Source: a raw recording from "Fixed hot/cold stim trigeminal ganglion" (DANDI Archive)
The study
Larval zebrafish with a nuclear calcium indicator in neurons are imaged by two-photon microscopy while flowing water is warmed and cooled in a fixed sequence, targeting the trigeminal ganglion (somatosensory neurons of the head); the archive also names the lateral hypothalamus.

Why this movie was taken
It is one of several planes per fish, each with its own run, and was not chosen for what it shows. Fish 47, 6 days old, nac -/-; Elavl3-H2B:GCaMP6s (nuclei brighten as calcium rises); plane index 5. 'vglut' in the file name may mean an unlisted second label. Single panel, 0.434 µm pixels (about 167 µm wide), no labels; neighbouring brain and ganglia may be included. It runs 0-1073 s in 198 frames, each averaging 5.4 s, so fast events are blurred. Fixed contrast, light smoothing, no motion or bleaching correction; sideways or depth shifts can mimic activity. Water: 25.0 °C at 0 s, 20.9 at 89 s, 24.8 at 149 s, 28.9 at 209 s, 31.9 at 246 s, 30.6 at 337 s, 21.2 at 430 s, 19.5 at 511 s, 24.3 at 565 s, 25.3 at 640 s, 30.1 at 684 s, 30.6 at 755 s, 26.1 at 825 s, 24.5 at 887 s, 19.5 at 980 s, 27.1 at 1043 s, 26.9 at 1073 s.

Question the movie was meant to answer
Does nuclear fluorescence in this plane change with water temperature, and if so where and when?

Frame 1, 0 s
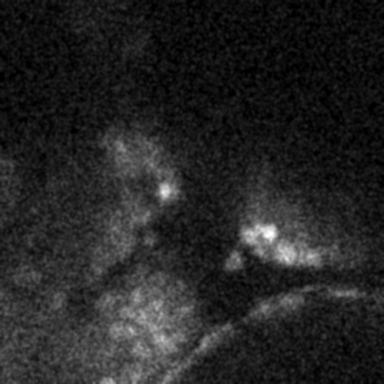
Neurons in this 6-day-old larva sit in separate groups, at rest in water at 25.0 °C, before the first cooling. Trigeminal sensory neurons have their cell bodies in a ganglion between brain and skin; each sends one branch to free endings in the head skin and another into the hindbrain. In other zebrafish work, some of these neurons respond to heat, partly through TRPV1 channels, and others to cold or to the rate of change. Firing lets calcium into the cell, and some reaches the nucleus, where H2B-GCaMP6s brightens, reporting activity slowly, over seconds.

Here a compact cluster of bright nuclei, with one dimmer nucleus set apart, lies near a thin curved band that is probably skin or another tissue boundary. That cluster may be the ganglion, but the plane alone does not prove it. A broad, dimmer, tightly packed mass of cells and a looser strand ending in one bright cell could be brain or a neighbouring ganglion.

Brightness in one frame mixes calcium with reporter expression and focus, possibly also a second label, so the bright nuclei are not necessarily firing. The test is whether individual nuclei brighten or dim as the water cools and warms, and do so again when the temperature repeats.

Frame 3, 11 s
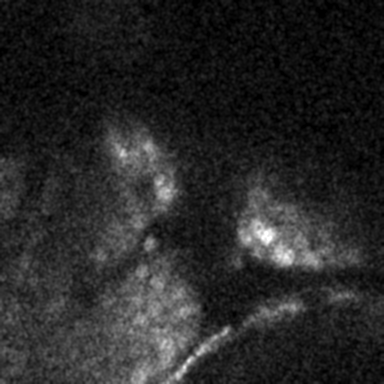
The tissue has most likely shifted in depth relative to the imaging plane, so different cells are now being sampled, and no response to temperature can be read from this interval. The lone nucleus beside the bright cluster fades steadily by 5 and 11 s, while a small nucleus between the strand and the packed mass becomes distinct. Over the same seconds the boundary band, which should not follow neuronal calcium, sharpens and shifts slightly. Falling calcium in the lone neuron could also dim its nucleus, but that would not change the band or bring several other cells into view together.

The new depth shows more of the anatomy. The bright cluster belongs to a larger, wedge-shaped group with many dimmer neurons behind its bright edge, which fits a ganglion without proving it is the trigeminal. The strand's single bright cell now appears as at least two neighbouring nuclei. The brightest cluster nuclei remain bright, so high reporter expression is as plausible as firing.

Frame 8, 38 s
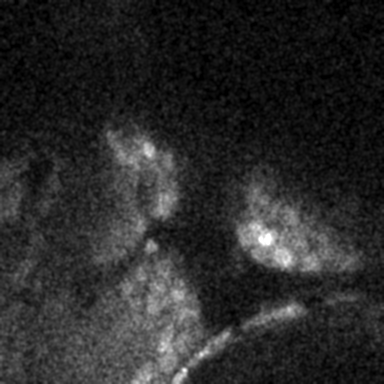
The neurons show no clear shared calcium response in this interval, and the tissue is probably still creeping through the imaging plane. In the strand, the paired nuclei at its lower end fade while another near its tip stands out by 38 s. Over the same period, dim neurons behind the wedge's bright edge and cells in the packed mass become easier to separate, and the boundary band thickens and changes outline. Drift explains these changes together better than opposite calcium changes in many cells.

Within the wedge-shaped group, one neuron's nucleus becomes the clear brightest from about 22 s and stays so, while its neighbours soften. That could be sustained calcium in one cell or its nucleus coming into focus. The small isolated nucleus climbs to a peak at 33 s and then drops back by about a third, remaining brighter than at the start. The water has cooled by less than 1 °C, to about 24.4 °C, so neither cell can be called cold-responsive.

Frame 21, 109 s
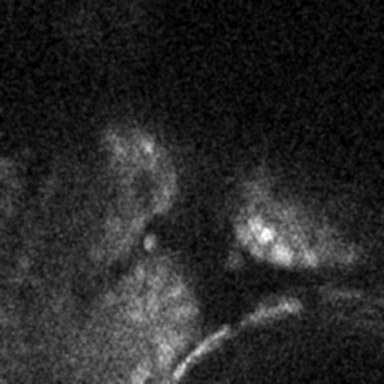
One small neuron between the strand and the packed mass gives the first plausible cooling-related signal. Its nucleus is modest at 49-60 s, clearly brighter from 76 to 98 s as the water falls from 24.3 °C (47 s) to 20.9 °C (89 s), then dimmer by 109 s. Holding bright across several frames exceeds its earlier flicker and fits calcium building up in the nucleus during firing. It was already about half as bright near 24.4 °C, so some of its signal precedes the cooling. Its position outside the wedge leaves its identity open, so it could be a sensory or a brain neuron.

Drift remains a serious alternative. The strand's tip nucleus fades over the same period and reappears at 109 s. By then the faint lone cell beside the wedge has also partly returned and the boundary band has softened, so the dimming in particular could be a depth shift.

The wedge's neurons show no shared cooling response. Its brightest nucleus stays bright from before the cold, but it sits at the top of the display range, so a further rise in that cell would not show.

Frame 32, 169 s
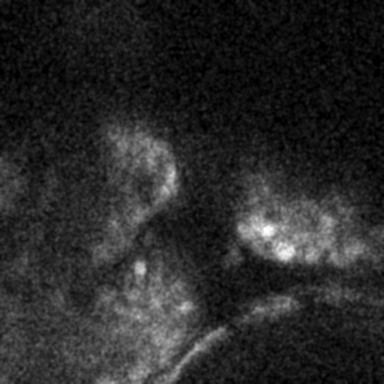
The head tissue probably moved abruptly between 158 and 169 s, early in the first warming (24.8 °C at 149 s, 28.9 °C at 209 s), bringing a new layer of cells into the plane. Neurons at the wedge's far end, barely visible before, now stand out as separate nuclei; a different small nucleus lights up at the edge of the packed mass, and the strand's curved side brightens. Warm-evoked calcium could raise any of these, but the boundary band blurs and changes shape at the same time, which favours a depth shift or tilt. Warmth may have made the larva move, though one coincidence cannot show that. If the far neurons fade on later cooling while the band stays put, a heat response becomes more likely.

Before this jump, the small neuron outside the wedge dims from 109 s to near background by 131 s while the wedge and band change little. That modestly strengthens the case for falling calcium after cooling, although local drift remains possible.

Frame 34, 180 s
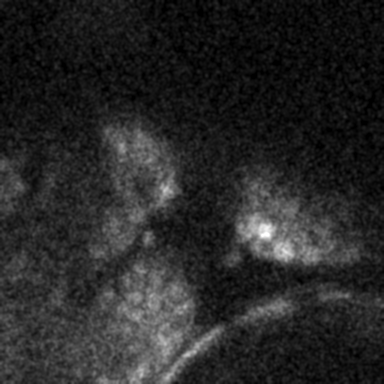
The head tissue is most likely settling back toward its earlier depth, which undoes most of the previous jump. Neurons at the wedge's far end fade at 174 s and again by 180 s, while the strand's curved side dims and its brightness gathers again in the corner nuclei. The boundary band blurs at 174 s, then sharpens into a thinner outline, as tissue moving through the plane would.

The water should still be warming toward 28.9 °C, so this fading argues against a sustained heat response in the far neurons; a brief response to warming onset remains possible. The nucleus at the packed mass's edge vanishes within one frame, quicker than H2B-GCaMP6s usually dims as calcium falls, which again favours movement.

The small neuron outside the wedge faintly reappears during this warming. Its earlier dimming may therefore have been partly a depth shift, which weakens the case for a cooling response. The wedge's brightest neuron stays bright throughout.

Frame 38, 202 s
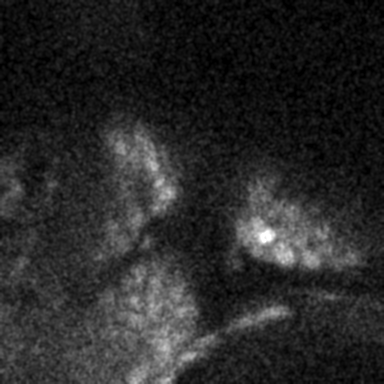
Neurons along the strand's curved side probably begin to raise their nuclear calcium as the water settles just below 29 °C (28.3 °C at 175 s, 28.9 °C at 209 s). Their nuclei brighten gradually from 180-185 s into a row of distinct cells by 196-202 s, and one low on the curve roughly doubles by 202 s while the packed mass hardly brightens. The same side brightened in the jump at 169 s, but that layer had already gone by 174-180 s, so this slower climb is not simply the jump returning. Whether these are sensory or brain neurons is unknown.

Movement still limits the reading. The wedge slips a little under 2 µm toward the boundary band by 202 s, while the band's end next to the packed mass breaks up and shifts, so the head is probably still sliding and tilting. A true response should recur in the later warming (near 684 s) with the band steady.

The wedge's brightest neuron stands out more sharply at 202 s, but its neighbours' outlines sharpen too, which favours focus over firing. Both isolated cells fade, and the small one outside the wedge faintly returns at 202 s, weakening its case as a cooling responder.

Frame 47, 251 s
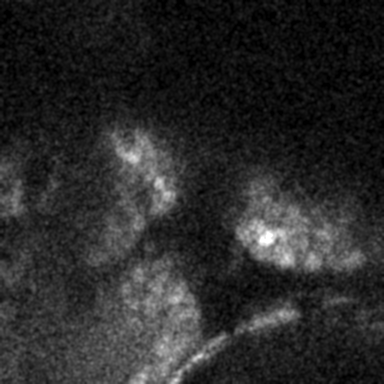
Neurons of the strand most likely respond to heat as the water climbs to its first peak (31.9 °C at 246 s), and they do so with different time courses. One nucleus midway along the curved side is brightest from 207 to 234 s and falls back by 251 s although the water is hotter, as an adapting or warming-sensitive cell would. Its neighbour lower down rises to about three times its level before warming and holds there, as a cell following heat itself would, and the tip nucleus also strengthens. The packed mass hardly brightens, so the rise is selective. In other work, trigeminal neurons expressing TRPV1 respond increasingly from 28 °C (PMC4294643), which fits this range, but nothing here shows that the strand is trigeminal or uses TRPV1.

The tissue also shifts between depths. At 218 s, and again at 251 s, the wedge's far neurons become more distinct and the boundary band separates into clearer segments, so their brightening is weak evidence of firing. The wedge's brightest neuron is too close to the top of the display range to judge.

The small neuron outside the wedge brightens for one frame at 223 s, is distinct at 234-240 s and is nearly gone at 251 s. These short appearances in hot water are probably focus, and they leave its cooling response uncertain.

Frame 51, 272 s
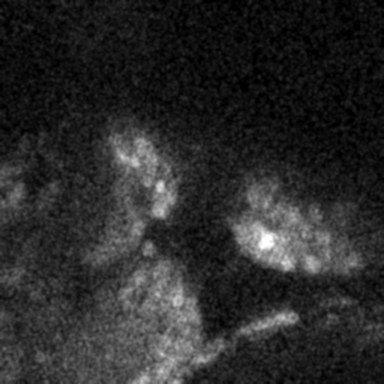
The strand's heat-responding neurons keep their calcium high just after the 31.9 °C peak, although the tissue has shifted again. The nucleus low on the curved side holds its raised level through 272 s, and nuclei near the tip and at the lower corner strengthen. Holding bright while the boundary band changes makes a depth shift a less likely source of this signal.

By 256 s the band's end beside the packed mass has lost its sharp outline and the small neuron outside the wedge has reappeared. That neuron weakens at 261 s and is distinct again by 272 s, still far below its level in the cold, so probably flickering with focus.

The wedge's neurons show no distinct heat response. Its brightest neuron stays bright, but at the top of the display range. One nucleus in the packed mass stands out more by 267-272 s, but it was already visible at 251 s, so sharper focus could account for it.

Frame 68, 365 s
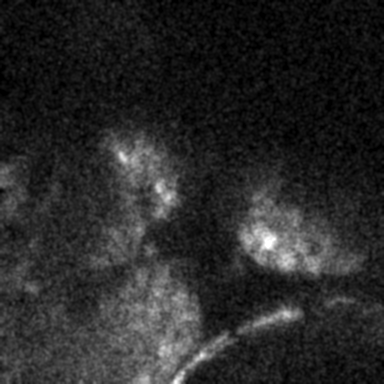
The strand's neurons hold their heat response through the hot plateau (30.6 °C at 337 s), which fits firing sustained by warmth. The nucleus low on the curved side stays near its raised level to 359 s, while the tip nucleus goes on strengthening and peaks about 349 s, some 100 s after the hottest water. So one cell tracks heat and another builds up slowly or follows the end of heating. From 272 to 316 s the wedge, strand and packed mass otherwise keep much the same pattern. At 332 s a nucleus beside the wedge's brightest neuron stands out, the wedge's far cells flash and the small neuron outside the wedge nearly vanishes, all in one frame, which points to a brief movement.

As the water starts down toward 21.2 °C (430 s), nuclei in the strand's middle and lower corner dim by 365 s, while the tip nucleus stays bright. Falling heat would do this, but by then the boundary band has become a thin, continuous curve, the wedge's far neurons have softened and a faint cell reappears beside the wedge, so part of the dimming may be a new layer.

The small neuron outside the wedge stays mostly dim, apart from a one-frame brightening at 300 s. The wedge shows no shared response that can be separated from these shifts.

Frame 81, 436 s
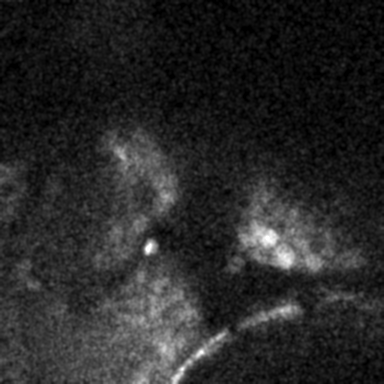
The small neuron between the strand and the packed mass now gives the strongest cooling-related signal so far, probably calcium building up in its nucleus as it fires. It is almost invisible at 376 s (about 27 °C) and faint at 387 s (26 °C), reaches half strength near 398 s (24.8 °C), and is strongest at 436 s, just after the water reaches 21.2 °C (430 s). The boundary band and the wedge's outline barely change across that rise, so a depth shift explains it less well. It also brightened in the first cooling. Its flickers in warm water may have been focus changes. Cold itself or falling temperature could drive it; if it stays bright near 19.5 °C (511 s), sustained cold is favoured.

Over the same seconds the strand's heat-responding neurons probably lose calcium. The nucleus low on the curved side falls to about half its plateau level by 409-436 s, and the tip nucleus fades more slowly. The small neuron and the strand thus move in opposite directions within the same plane, which a single loss of focus would not readily produce.

In the wedge, a second nucleus beside the brightest one stands out from 376 s and persists, a weaker candidate. The faint cell beside the wedge returns, so some drift continues.

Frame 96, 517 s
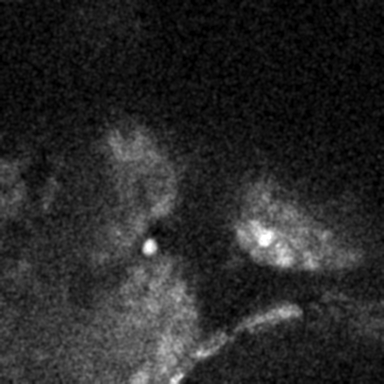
The small neuron between the strand and the packed mass stays bright throughout the cold phase, which fits a response to sustained cold better than one to the speed of cooling. Its nucleus holds near its 436 s level through 517 s, while the water falls only from 21.2 to 19.5 °C (511 s), far more slowly than during the drop that first brightened it. Continued firing would keep nuclear calcium high.

The tissue keeps drifting: the faint cell beside the wedge fades by about 463 s, and the boundary band beside the packed mass blurs and breaks up by 490 s. Because the small nucleus stays bright as those structures change, focus alone explains it less well, though its rounder outline at 517 s may mean it is better centred in the plane.

In the wedge, the brightest neuron persists while bright neighbours soften, so the second nucleus there is now a weaker cold candidate. Rewarming to 24.3 °C (565 s) should dim the small neuron if cold drives it.

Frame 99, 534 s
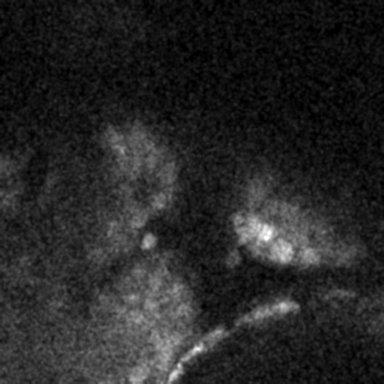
The small neuron between the strand and the packed mass is probably lowering its calcium as the cold ends, as predicted for a cold-driven cell. Its nucleus is still bright at 523 s, then drops sharply by 528 s and stays dim but visible at 534 s, while the water goes from 19.5 °C (511 s) toward 24.3 °C (565 s). A fall over several seconds fits calcium clearing from the nucleus once firing slows.

The head tissue also moves, so the test is not clean. The whole scene slips about 2 µm, the faint cell beside the wedge returns, and the boundary band sharpens beside the packed mass. Yet this neuron was at its brightest at 436 s when that faint cell was also in view, so returning to a similar layer need not dim it. Warming could itself shift the tissue, however.

In the wedge, a rounded nucleus beside the brightest one becomes better defined, probably through focus. No shared rewarming response appears.

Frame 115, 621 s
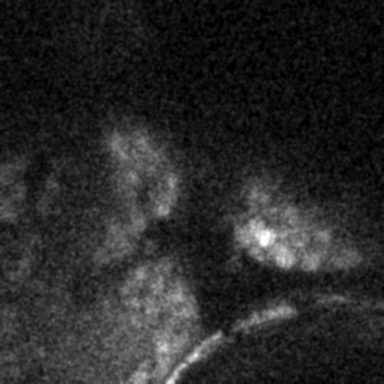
The small neuron between the strand and the packed mass probably returns to low calcium as the cold ends, completing the fall predicted for a cold-driven cell. Its nucleus is still distinct at 534 s, dimmer at 550 s, faint at 561 s and almost lost at 577 s, as the water reaches 24.3 °C (565 s). This gradual decline fits slow calcium clearance seen through H2B-GCaMP6s. From 534 to 561 s the faint cell beside the wedge stays in view and the boundary band keeps its form, so a depth shift explains the dimming less well. The neuron reappears for one frame at 599 s, at less than half its cold level, and that flicker may be focus.

From about 577 s the tissue drifts again: the faint cell beside the wedge fades, and by 621 s the wedge's far neurons and the strand's lower corner are clearer. Those changes are therefore poor evidence for warm-evoked firing. The wedge's brightest neuron persists, with no shared response among its neighbours.

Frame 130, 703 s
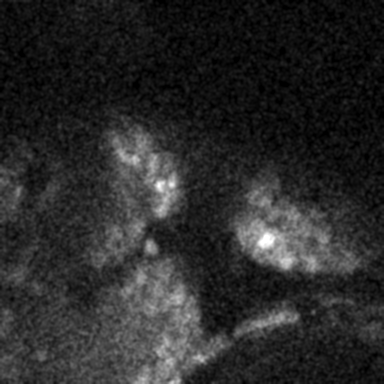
Neurons along the strand's curved side again brighten with heat, probably as calcium accumulates in their nuclei while the water warms from 25.3 °C (640 s) to 30.1 °C (684 s). The nucleus low on the curve, which also rose in the first heating, is low at 664 s, clearly brighter at 670 s (about 29 °C) and strong by 686-703 s. Its onset thus comes near 28-29 °C both times. A close neighbour that stayed dim in the first heating joins it by 686 s, and a nucleus midway along the curve peaks about 692 s and has begun to weaken by 703 s, repeating the brief response of the first warming. At 686 s the boundary band looks much as it did at 621-632 s, when the low nucleus was dim, so a depth shift explains the onset less well.

By 703 s the band beside the packed mass has blurred and shifted, so part of the later increase could be drift. The small neuron outside the wedge is visible at 626-643 s in water near 25 °C, fades as warming begins, then reappears at 697-703 s in hot water at roughly half its cold level. A depth shift could explain this, but it weakens my cold-specific reading. The wedge shows no shared heat response.

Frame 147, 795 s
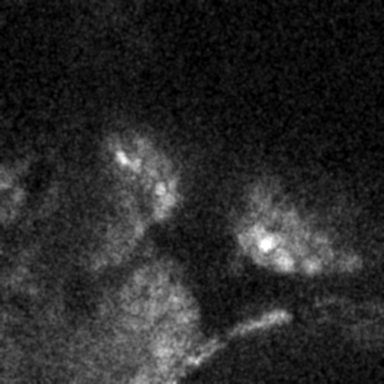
The strand's heat-responding neurons keep their calcium high through the second hot plateau and then separate as cooling begins. Both nuclei of the pair on the curved side stay bright from 703 to 763 s, around the 30.6 °C reading at 755 s, while the boundary band sharpens and breaks into segments. From 779 s one of them weakens to little more than half its peak, but the other stays near its plateau level through 795 s, as the water heads for 26.1 °C (825 s). The nucleus near the strand's tip keeps strengthening and is brightest at 795 s, again after the hottest water, as it was at 349 s. Sustained firing with a cell-specific delay would produce this, and its recurrence in a second heating strengthens the heat reading.

The faint cell beside the wedge returns slightly by 795 s, so cooling may also shift the tissue the same way each time, and the loss of the one pair nucleus is less secure.

The small neuron outside the wedge fades with flickers from 703 s and is close to background by 763 s in hot water, so its brief brightening was not a sustained heat response. The final cooling will retest it. The wedge's brightest neuron persists.

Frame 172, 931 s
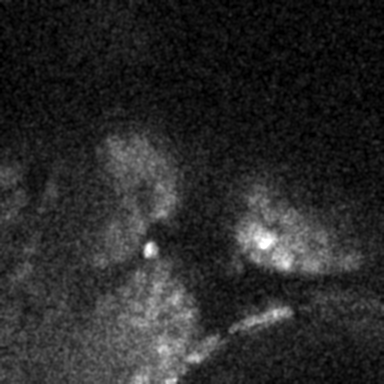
The small neuron between the strand and the packed mass most likely fires again in the cold, its third rise in three coolings. Its nucleus is faint as the water cools from 29 to 26 °C, flickers at up to about half its cold level between 844 and 882 s (25.6-24.6 °C), drops at 888-893 s, then climbs quickly to be bright by 910 s and brighter at 931 s, as the water falls from 24.5 °C (887 s) toward 19.5 °C (980 s). The wedge and boundary band barely change between 888 and 910 s, so calcium entering the nucleus explains the onset better than a depth shift. The rise starts as cooling steepens below about 24 °C, so both the cold reached and the faster cooling could trigger it, and its half-strength flickers above that may be focus or early firing.

The strand's heat-responding neurons probably lose calcium over the same cooling. The nucleus low on the curved side stays raised at about 25 °C until 888 s, well after the heat, then falls to half its plateau level by 931 s; the tip nucleus holds to 882 s and fades likewise. The strand dimmed in the same way in the second cooling. The band's segments thicken by 931 s, so drift may add to it. The wedge's brightest neuron persists, with no shared response around it.

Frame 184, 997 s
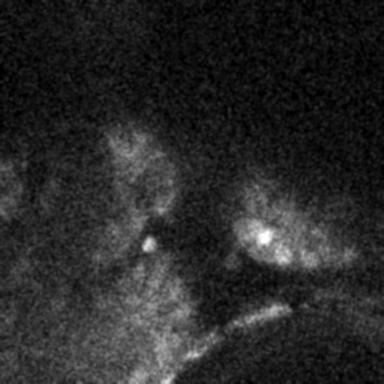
The small neuron between the strand and the packed mass keeps its calcium high through the coldest water, as it did in the second cooling, which again fits firing sustained by cold itself rather than by the speed of cooling. Its nucleus stays bright from 931 s and is strongest around 959-986 s, as the water reaches 19.5 °C (980 s).

It dims at 948-953 s and recovers by 959 s, with the faint cell beside the wedge clearer during the dip, so that is probably a depth shift. At 991 s it drops to about half for a single frame and partly recovers at 997 s. Calcium would hardly leave and refill the nucleus that fast, so a small local movement is likelier, although the rest of the scene hardly changes. Neither dip can be called a rewarming response. This also weakens my 534 s argument that the layer containing that faint cell need not dim this neuron. A fall that continues toward 27.1 °C (1043 s) would be better evidence.

The strand's neurons stay dim, as they did in the earlier deep cold, which suits neurons driven by heat. The wedge shows no shared cold response; its brightest nucleus looks crisper by 986-997 s, probably through focus.

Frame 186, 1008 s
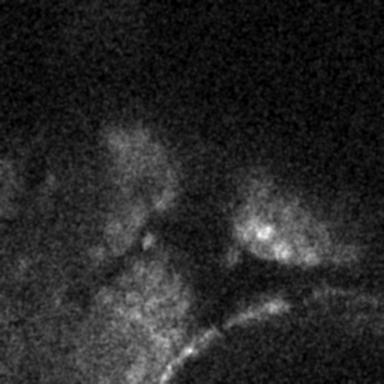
The small neuron between the strand and the packed mass is probably starting to lose calcium as the cold ends, but movement again spoils the timing. Its nucleus dims in two steps, at 1002 and 1008 s, while the water warms from 19.5 °C (980 s) toward 27.1 °C (1043 s). Slowing cold-driven firing would produce such a fall, and this continues the dimming noted at 997 s instead of recovering as it did after 953 s.

The head also slides by roughly 2 µm, the boundary band beside the packed mass sharpens into a thin continuous curve, and nuclei in that mass and the strand's lower corner become clearer. The wedge's brightest neuron dims too, despite having followed no temperature so far, so a depth shift probably contributes to both losses. Rewarming was accompanied by a similar slip at 528-534 s, so warming itself may move the tissue. No group shows a shared warm response.

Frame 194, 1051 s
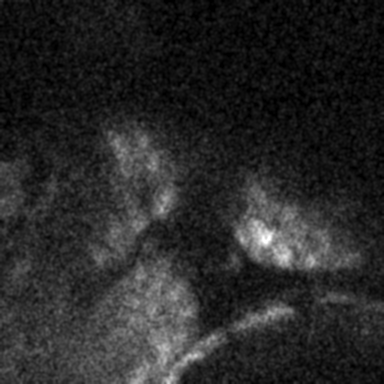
The small neuron between the strand and the packed mass most likely settles to low calcium as the cold ends, supplying the continued fall that the last two notes lacked. Its nucleus is still distinct at 1008 s, almost lost at 1013 s, and returns only faintly at 1024 and 1046 s as the water warms to 27.1 °C (1043 s). The boundary band and the faint cell beside the wedge look much the same at 1008 and 1013 s, which favours ending cold-driven firing. The final drop is abrupt for H2B-GCaMP6s, however, so a small local depth shift may have sharpened it. The cell has now dimmed after all three coolings.

By 1051 s, nuclei along the strand's curved side and lower corner stand out again. Warmth could be reactivating them, but the wedge's far neurons sharpen and the band shifts by a few micrometres in the same frame, so a new layer is at least as likely. The wedge's brightest neuron persists, with no shared warm response.

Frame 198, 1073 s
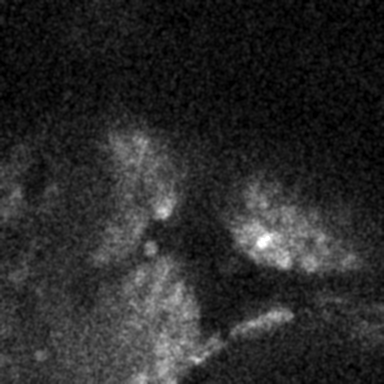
The small neuron between the strand and the packed mass reappears in warm water, most likely because the tissue has shifted depth again. Its nucleus is absent at 1051-1057 s, faint at 1062-1068 s and distinct at 1073 s, although the water stays near 27 °C. Over the same seconds the boundary band beside the packed mass breaks up, the faint cell beside the wedge fades, and another small isolated nucleus appears on the packed mass's far side. Warm-evoked firing is possible, but these joint changes favour focus.

I was therefore too confident at 1051 s that this cell had settled to low calcium; part of that loss was probably depth. It is still less than half as bright as in the cold, however, and its rises in the second and third coolings, with the band nearly steady, remain the best evidence for a cold response.

The strand's lower corner nucleus brightens steadily from 1051 s and the nucleus low on the curved side rises only slightly, far short of its level in hot water. That fits heat cells whose response began near 28-29 °C in both heatings, since this water has not reached it, while the corner cell may just be coming into focus. The wedge ends without a shared temperature response.

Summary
Trigeminal sensory neurons carry temperature signals from head skin to hindbrain. When neurons fire, calcium reaches their nuclei and H2B-GCaMP6s brightens over seconds. This plane holds a wedge-shaped group that may be the trigeminal ganglion, a strand, a packed cell mass and a small neuron between the last two; the strand could be brain.

Two opposite signals recur. The small neuron brightened in all three coolings (76-98 s, 403-523 s and 910-986 s), reaching at least three times its hot-water level, and faded after each. The strand's neurons brightened in both long heatings: one nucleus low on its curved side held nearly three times its cold level at about 202-376 s and 670-812 s. The small neuron also showed weaker, short appearances in warm water (223-240, 300, 643, 703 and 1073 s), probably partly focus. The wedge showed no shared response that could be separated from movement; its brightest neuron lay near the top of the display range, so its steadiness cannot be judged. The tissue slid and changed depth repeatedly, mostly during rewarming.

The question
Yes, in part of the plane. Nuclear fluorescence probably follows cold in the small neuron: nearly invisible at 376 s, bright from 403 s and held to 523 s, with a second clean onset at 893-910 s. The boundary band barely changed across either onset. It follows heat in several strand neurons, which rose from about 185 s and 670 s, near 28-29 °C both times. At 234 s the low nucleus was about three times brighter than at 621-632 s (25 °C), when the rest of the scene looked closely alike, so depth alone is unlikely. The neighbouring plane of the same fish, run separately, repeats both: a cold-bright cell at the same place and a strand brighter in both heatings. The first cooling is weaker evidence, as the small neuron was already half bright near 24.4 °C. Wedge responses could be hidden by movement.

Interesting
1. Strand neurons differed in timing. A mid-curve nucleus peaked during warming (207 and 692 s) and faded while the water stayed hot; the low nucleus held through the heat; the tip nucleus peaked late (349 and 795 s) and outlasted it. This could be adapting, sustained and slowly accumulating activity, as in a circuit reading both warming and warmth. Moderate confidence in the heat link, low in the classes, because depth also changed. Heat steps at different speeds, with volume imaging and a calcium-independent nuclear label, would test them.

2. The small neuron seems to respond to cold level, perhaps also to cooling speed. It stayed bright in slowly changing cold water, but its steepest rises came during fast cooling, from about 26 °C in the second cooling and 24 °C in the third, so no single threshold fits. Moderate confidence in the cold link. Slow and fast cooling to the same temperature would separate level from speed, and tracing its processes would show whether it is sensory.

3. The head slid about 3 µm in all three rewarmings from cold, peaking near 175-180, 553 and 1024 s, and the neighbouring planes slid likewise. This could be muscle activity or thermal expansion of the mount; its cause is unknown. Comparing paralysed fish and beads in agarose would help.

